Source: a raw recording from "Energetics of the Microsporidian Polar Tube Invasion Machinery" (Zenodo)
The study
The authors film live spores of the microsporidian Anncaliia algerae in a polar tube firing (germination) assay. The polar tube is the parasite's invasion machinery. They vary the viscosity of the medium with methylcellulose, a thickener, at 0 (control), 0.5, 1, 2, 3 and 4%.

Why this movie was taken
It is one of many single-spore recordings, here spore 8 in 2% methylcellulose, made so that firing can be compared across viscosities. One greyscale channel of high-speed transmitted light (exact contrast method uncertain); there is no fluorescent marker, and brightness reflects refraction and focus. Single panel, 64.5 x 28.5 µm, 0.1524 µm per pixel. 261 frames, 7.59 ms apart (about 132 per second), 0 to 1.97 s; even spacing is assumed because some file timestamps are irregular. Time 0 is only the clip start; the germination trigger, its timing and the temperature are unknown. The authors cropped the clip in space and time around one spore, so other spores and their tubes may be in view. All frames are kept, with light smoothing and a fixed contrast curve that boosts faint detail. No projection is mentioned; out-of-focus parts may be hard to see.

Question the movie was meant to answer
How does polar tube firing proceed in medium of this viscosity, and how does it compare with other methylcellulose concentrations?

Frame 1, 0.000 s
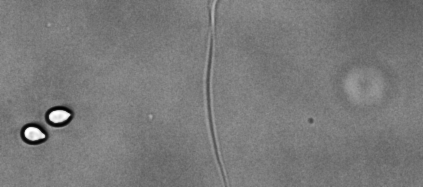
Each *Anncaliia algerae* spore is a dormant parasite cell sealed in a tough chitin-and-protein wall. From other work, its polar tube lies coiled inside, attached at the anterior end by an anchoring disc, with a membranous polaroplast toward the front and a vacuole at the rear. On germination, internal pressure, usually attributed to osmotic water influx, is thought to rupture the wall at the apex. The tube then shoots out, probably turning inside out like a sleeve, and the infectious sporoplasm is squeezed through it, normally into a host cell. Here there is no host: 2% methylcellulose raises the drag on the emerging tube, testing how the spore's driving machinery copes with extra external resistance.

Two neighbouring spores, each about 4 µm long, appear unfired, since neither has a tube at its tapered end, which is probably the anterior pole, though shape alone cannot prove it. Their bright, strongly refracting interiors cannot show that they are loaded, because a fired spore in this assay can look equally bright. The long filament crossing mid-field, connected to neither spore, is most likely a tube already discharged by a spore outside the crop. Intact appearance does not exclude that germination has begun internally, since pressure is invisible here.

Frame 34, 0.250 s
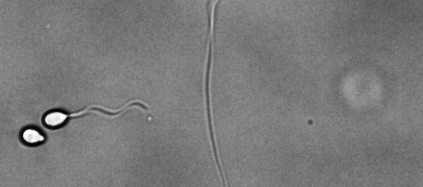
The spore nearer the old tube has germinated: its wall has opened at the tapered end, confirming that pole as anterior, and its polar tube is firing. A faint nub is doubtful at 0.121 s but about 1 µm long by 0.167 s. The tube then reaches roughly 7 µm by 0.212 s and 13 µm by 0.250 s, about 130–140 µm/s, so firing began slowly and became fast and sustained despite the thickened medium.

The first bend stays put while new length appears beyond it. This favours addition at the advancing tip, as expected if the tube everts, over pushing of a finished tube from the base. The regular waves may be a helical path seen in projection. Between about 0.18 and 0.20 s, just as the tube accelerates, the spore jumps backward by roughly a quarter of a micrometre while its neighbour barely moves, suggesting recoil against drag on the tube.

The firing spore shows no visible collapse, but its still-bright interior cannot tell whether the sporoplasm has begun to leave. The neighbour remains unfired.

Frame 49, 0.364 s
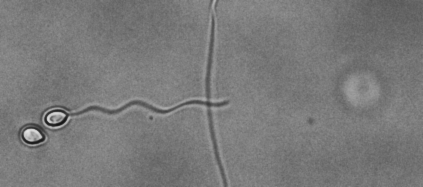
The germinated spore keeps firing: the tube lengthens from about 13 to 26 µm in 0.114 s, roughly 110–120 µm/s on average. Its projected advance dips to about 80–90 µm/s between roughly 0.27 and 0.31 s, just as the newest segment slants steeply through the focal plane, then returns to about 120–140 µm/s. The dip is therefore probably travel in depth rather than a stall, and the spore's drive still overcomes drag in this medium. Established bends hold their positions while new ones form at the front, further favouring tip addition by eversion. The tip passes the old tube by 0.349 s without visibly displacing it, probably at a different depth.

Inside the firing spore, small dark features appear toward the rear by 0.273 s, while the neighbour looks unchanged. They may reflect tube coils leaving or the posterior vacuole changing shape. The later dimming and ringed outlines affect both spores and the old tube, indicating a focus shift, so they cannot show emptying. The firing spore's interior nevertheless looks more structured than its neighbour's; sporoplasm transfer is not resolved, and the neighbour remains unfired.

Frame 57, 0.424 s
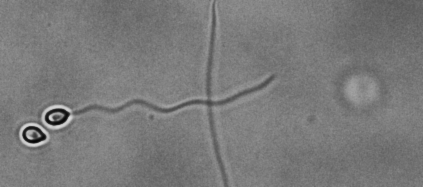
The germinated spore is still driving its polar tube outward at full pace: the tube gains about 8 µm in 0.060 s, reaching roughly 34 µm. The mean is about 130 µm/s with no pause, matching the rate before the brief dip of the last interval, so that dip was not the start of a slowdown. Although the tube is longer, the spore's drive shows no sign of running out. If eversion adds length only at the tip, the tube already laid down should not have to slide through the thick medium, which may help explain the steady rate.

The older bends again hold their places. Beyond the old tube, the new tube veers away from its earlier axis with shallower waves, so its course is not a simple regular helix.

As focus shifts, the unfired neighbour also gains a dark centre and heavy rim. This weakens the earlier reading of the firing spore's dark features as departing coils or a changing vacuole. Emptying and sporoplasm passage remain unresolved.

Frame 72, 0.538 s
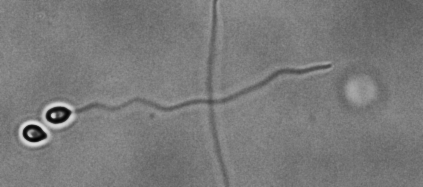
The germinated spore is now slowing its firing, for the first time in this clip. The polar tube gains only about 9 µm in 0.114 s, reaching roughly 43 µm. Its rate falls from about 150 µm/s at the start to 60–75 µm/s mid-interval and about 45–50 µm/s at the end. The tip stays sharp, so steep travel out of focus is unlikely to explain all of this.

Bends behind the tip still hold, including the newest one, as expected from tip eversion. If the laid-down tube does not slide, external drag should grow little with length. The slowdown therefore probably reflects falling driving pressure, dwindling unfired tube, or rising friction inside the longer tube; these frames cannot separate them.

A bright region becomes distinct at the firing spore's rear from about 0.46–0.49 s and persists. The unfired neighbour lacks so distinct a feature, so internal rearrangement, possibly vacuole expansion, is plausible again, although focus is still shifting. Sporoplasm passage remains unseen.

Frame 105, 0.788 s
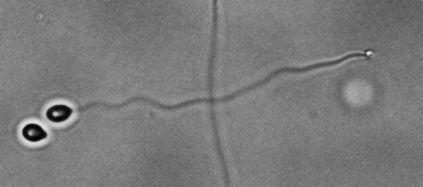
The germinated spore's polar tube stops advancing across the field at roughly 48–50 µm, but its tip is probably turning into depth, so firing may not have ended. The tube still advances at about 55 µm/s until 0.621 s, then at about 28 µm/s to 0.667 s and about 10 µm/s to 0.705 s; later projected growth is barely measurable. Falling driving pressure, dwindling unfired tube or rising internal friction could each contribute to this run-down, but a tip heading along the line of sight would also look slower than it is.

As projected advance ends, a refractile bead about 1 µm across appears at the tip, faint at 0.667 s and clear from 0.705 s, and scarcely grows afterward. It is most likely the terminal tube bending and seen nearly end-on: in other spores filmed in 2% methylcellulose, similar beads come and go where the tube's tip coils through the focal plane. A first trace of sporoplasm is less likely but not excluded.

Proximal bends hold. By 0.788 s the unfired neighbour also shows a small bright rear spot, which weakens the evidence that the firing spore's spot is an expanding vacuole.

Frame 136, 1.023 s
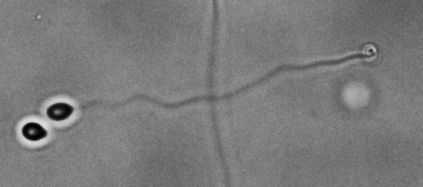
The germinated spore's tube end is probably still coiling outward: the bead becomes a small ring that most likely is a loop of the terminal tube coming into the focal plane. The main tube keeps its length, and the bead changes little until about 0.95 s. It then opens into a rounded body roughly 2 µm across by 1.023 s, with a dark centre and a double outline that runs on from the tube, as expected of a curled filament rather than a filled droplet. From other work, extruded *A. algerae* tubes can end in a J-shaped hook (PMC10468886), so curling here fits the tube's own structure. A sporoplasm droplet remains possible.

If the loop is newly everted tube, the spore still has some driving pressure and unfired tube after 0.7 s; alternatively, tube already out may only be swinging into view. No moving cargo is resolved within the tube, and the tube has not shortened, as tubes of this species are reported to do once sporoplasm is released (PMC10468886). The rear bright spot fades in both spores, so it cannot show emptying, and the neighbour remains unfired.

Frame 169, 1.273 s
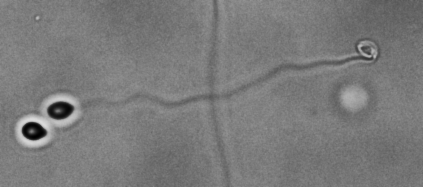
The fired tube's end curls into a wider loop, probably still lengthening slowly, and the loop then begins to tilt. The ring widens from about 2 to 3 µm by roughly 1.11–1.15 s, then nearly stops growing. From about 1.19 s it goes from round to a tilted oval, with a bright spot where it meets the main tube. The terminal tube runs along the ring's side and turns back at its far edge, so the ring's wall looks continuous with the tube, as expected of one turn of a coil.

That widening would take roughly 3 µm of extra filament in about 0.13 s, near 20 µm/s, far below the earlier firing rate, if the loop lay flat throughout. It is therefore consistent with a weak residual drive, but tube already out that swings into focus could look the same. A sporoplasm droplet is unlikely: the centre stays dark and open, and a 3 µm sphere would rival the spore's own volume.

The main tube neither shortens nor straightens along most of its length, and neither spore shows clear emptying, so cargo release is not demonstrated. The neighbour remains unfired.

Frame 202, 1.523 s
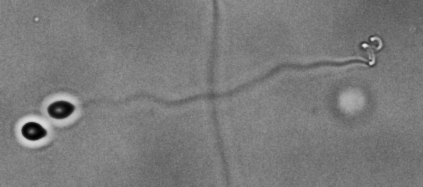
The distal end of the fired tube is reorganising from a closed ring into an open, curled filament. The oval narrows and folds by 1.356 s. By 1.394 s it has become a short double-edged stalk, a loop and a bright knob, and the loop then opens into a hook by 1.523 s. A simple intact droplet should not unwind like this, so the loop is almost certainly tube, and the bright knob is probably a place where it turns along the line of sight. The double-edged stalk is the tube with both walls visible.

The stalk, hook and knob together measure roughly 8 µm, close to the perimeter of the earlier ring, so little new length need have been added in this interval. Elastic relaxation, residual flow or the coil rotating in depth could each open it. Another spore filmed at 2% methylcellulose passes through the same ring and hook, which suggests a regular terminal curl rather than an accident. The knob might still hold a little cargo, but delivery is unproven. Most of the tube keeps its course and length, while its last few micrometres swing by about 0.4 µm toward a drifting unfocused body. The neighbour remains unfired.

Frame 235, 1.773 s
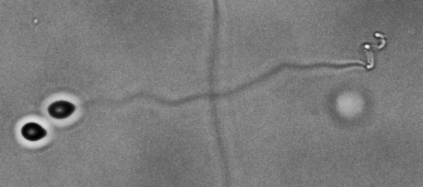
The fired tube's end is still opening, but slowly, and its spore shows no sign of renewed fast firing. The bent terminal segment straightens: the hook's bright end moves about 1.5 µm relative to the sharp bend where this segment joins the main tube (roughly 6 µm/s). The gap between the hook's end and the knob widens from about 1.6 to 2.3 µm, and the stalk swings more upright. The parts keep their identity as they spread, as expected of a curled tube. Slow elastic recovery of a bent tube against viscous drag is a likely cause; weak residual flow or rotation in depth remains possible, and true lengthening cannot be separated from uncurling. A faint side prong begins to show at the hook's outer bend from about 1.73 s, so the hook's bright end may be another turn in depth rather than the tube's true tip.

The distal tube also shifts about half a micrometre together with an unfocused body nearby, while both spores stay put. Slow drift of the medium therefore probably carries the flexible tube passively. The knob neither grows nor detaches, so cargo release remains unproven, and the neighbour is still unfired.

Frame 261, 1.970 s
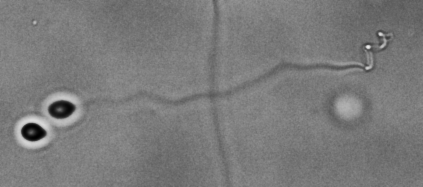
The fired tube's end is still slowly rearranging, while the rest of the tube and both spores change little. The curl opens further (gap between hook end and knob about 2.3 to 2.8 µm), and the faint prong at the hook's outer bend lengthens to about 1 µm, leaving it forked. The prong could be slow terminal extension, roughly 5 µm/s, a loop rotating into view, or a trace of expelled material. A similar fork forms at the coiled tube end of another spore filmed in 2% methylcellulose, which favours tube. Continued drift of the nearby body and distal tube favours passive motion for part of this change.

In 2% methylcellulose, this spore fired about 48–50 µm of visible tube in roughly 0.6 s, peaking near 140 µm/s, before the slow terminal phase. The main tube has neither shortened nor straightened overall, whereas this species' tube is reported to shorten once sporoplasm is released (PMC10468886). Neither spore visibly empties, cargo delivery remains unproven, and the neighbour has not fired. A viscosity effect requires comparison with the other recordings.

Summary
From other work, a microsporidian spore is a pressurised capsule: germination opens its wall at the apex and drives out a coiled polar tube, probably by eversion, through which the sporoplasm travels. Here one *Anncaliia algerae* spore began firing at about 0.12–0.17 s and recoiled by about a quarter of a micrometre as the tube accelerated. The tube lengthened at roughly 110–140 µm/s, with a brief dip that was probably travel in depth, reaching about 34 µm at 0.424 s. It slowed from about 0.45 s and nearly stopped advancing across the field by 0.7 s at about 48–50 µm. Established bends held their places during elongation, favouring tip addition. The tube's end then formed a bead (from 0.667 s), a ring (about 1.0–1.3 s) and an opening hook (from about 1.4 s). These are most likely one curling tube end passing through focus, as in other spores of this assay, so firing may have continued slowly after 0.7 s. Cargo delivery was never demonstrated: no separate droplet appeared and the main tube did not shorten. The neighbour stayed unfired. Focus shifts made both spores look different, so emptying cannot be judged.

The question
The movie answers the first half partly and the comparison not at all by itself. In 2% methylcellulose, this spore fired about 48–50 µm of tube in roughly 0.6 s. It began slowly, ran fast without a clear stall (0.21–0.45 s), then decelerated (0.46–0.79 s). The thickened medium therefore did not prevent rapid, extensive firing. Lengths are projected, so they are minimum values, and the terminal curl adds roughly 8 µm; the true end of firing is uncertain. Among single recordings, two other 2% spores peaked at roughly 200 and 380 µm/s, one 0.5% spore at about 300 and one control above 400. This spore is thus slow, but spores at the same viscosity differ so much that these few cannot show whether viscosity changed speed, length or duration; that needs many spores at each concentration.

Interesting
1. The tube kept its bends in place while its tip advanced. This could mean eversion spares the laid-down tube from sliding, limiting external drag. I am fairly confident of the stationary bends, less so of the mechanism. Beads stuck to the outer tube would test it: under eversion they should stay put.

2. The tube's end curled and slowly opened after fast elongation. Extruded *A. algerae* tubes are known to end in a J-shaped hook (PMC10468886), and some tube proteins, PTP4 and PTP7, mark only the terminal end (PMC10229552), so the tip may be built differently. I am confident that this is tube; whether it is late extension at low pressure, elastic recovery or rotation is unclear. Labelling tip and shaft proteins, with fast three-dimensional imaging, would separate these.

3. The fired spore kept a dark, intact-looking outline resembling its unfired neighbour's, without obvious collapse, and its tube did not shorten as reported after sporoplasm release (PMC10468886). It may retain its cargo at the end of this clip, or incoming water may replace what leaves. My confidence is low because of defocus. Focus-locked imaging with cytoplasmic and nuclear dyes, plus volume measurement before and after firing, would test this.

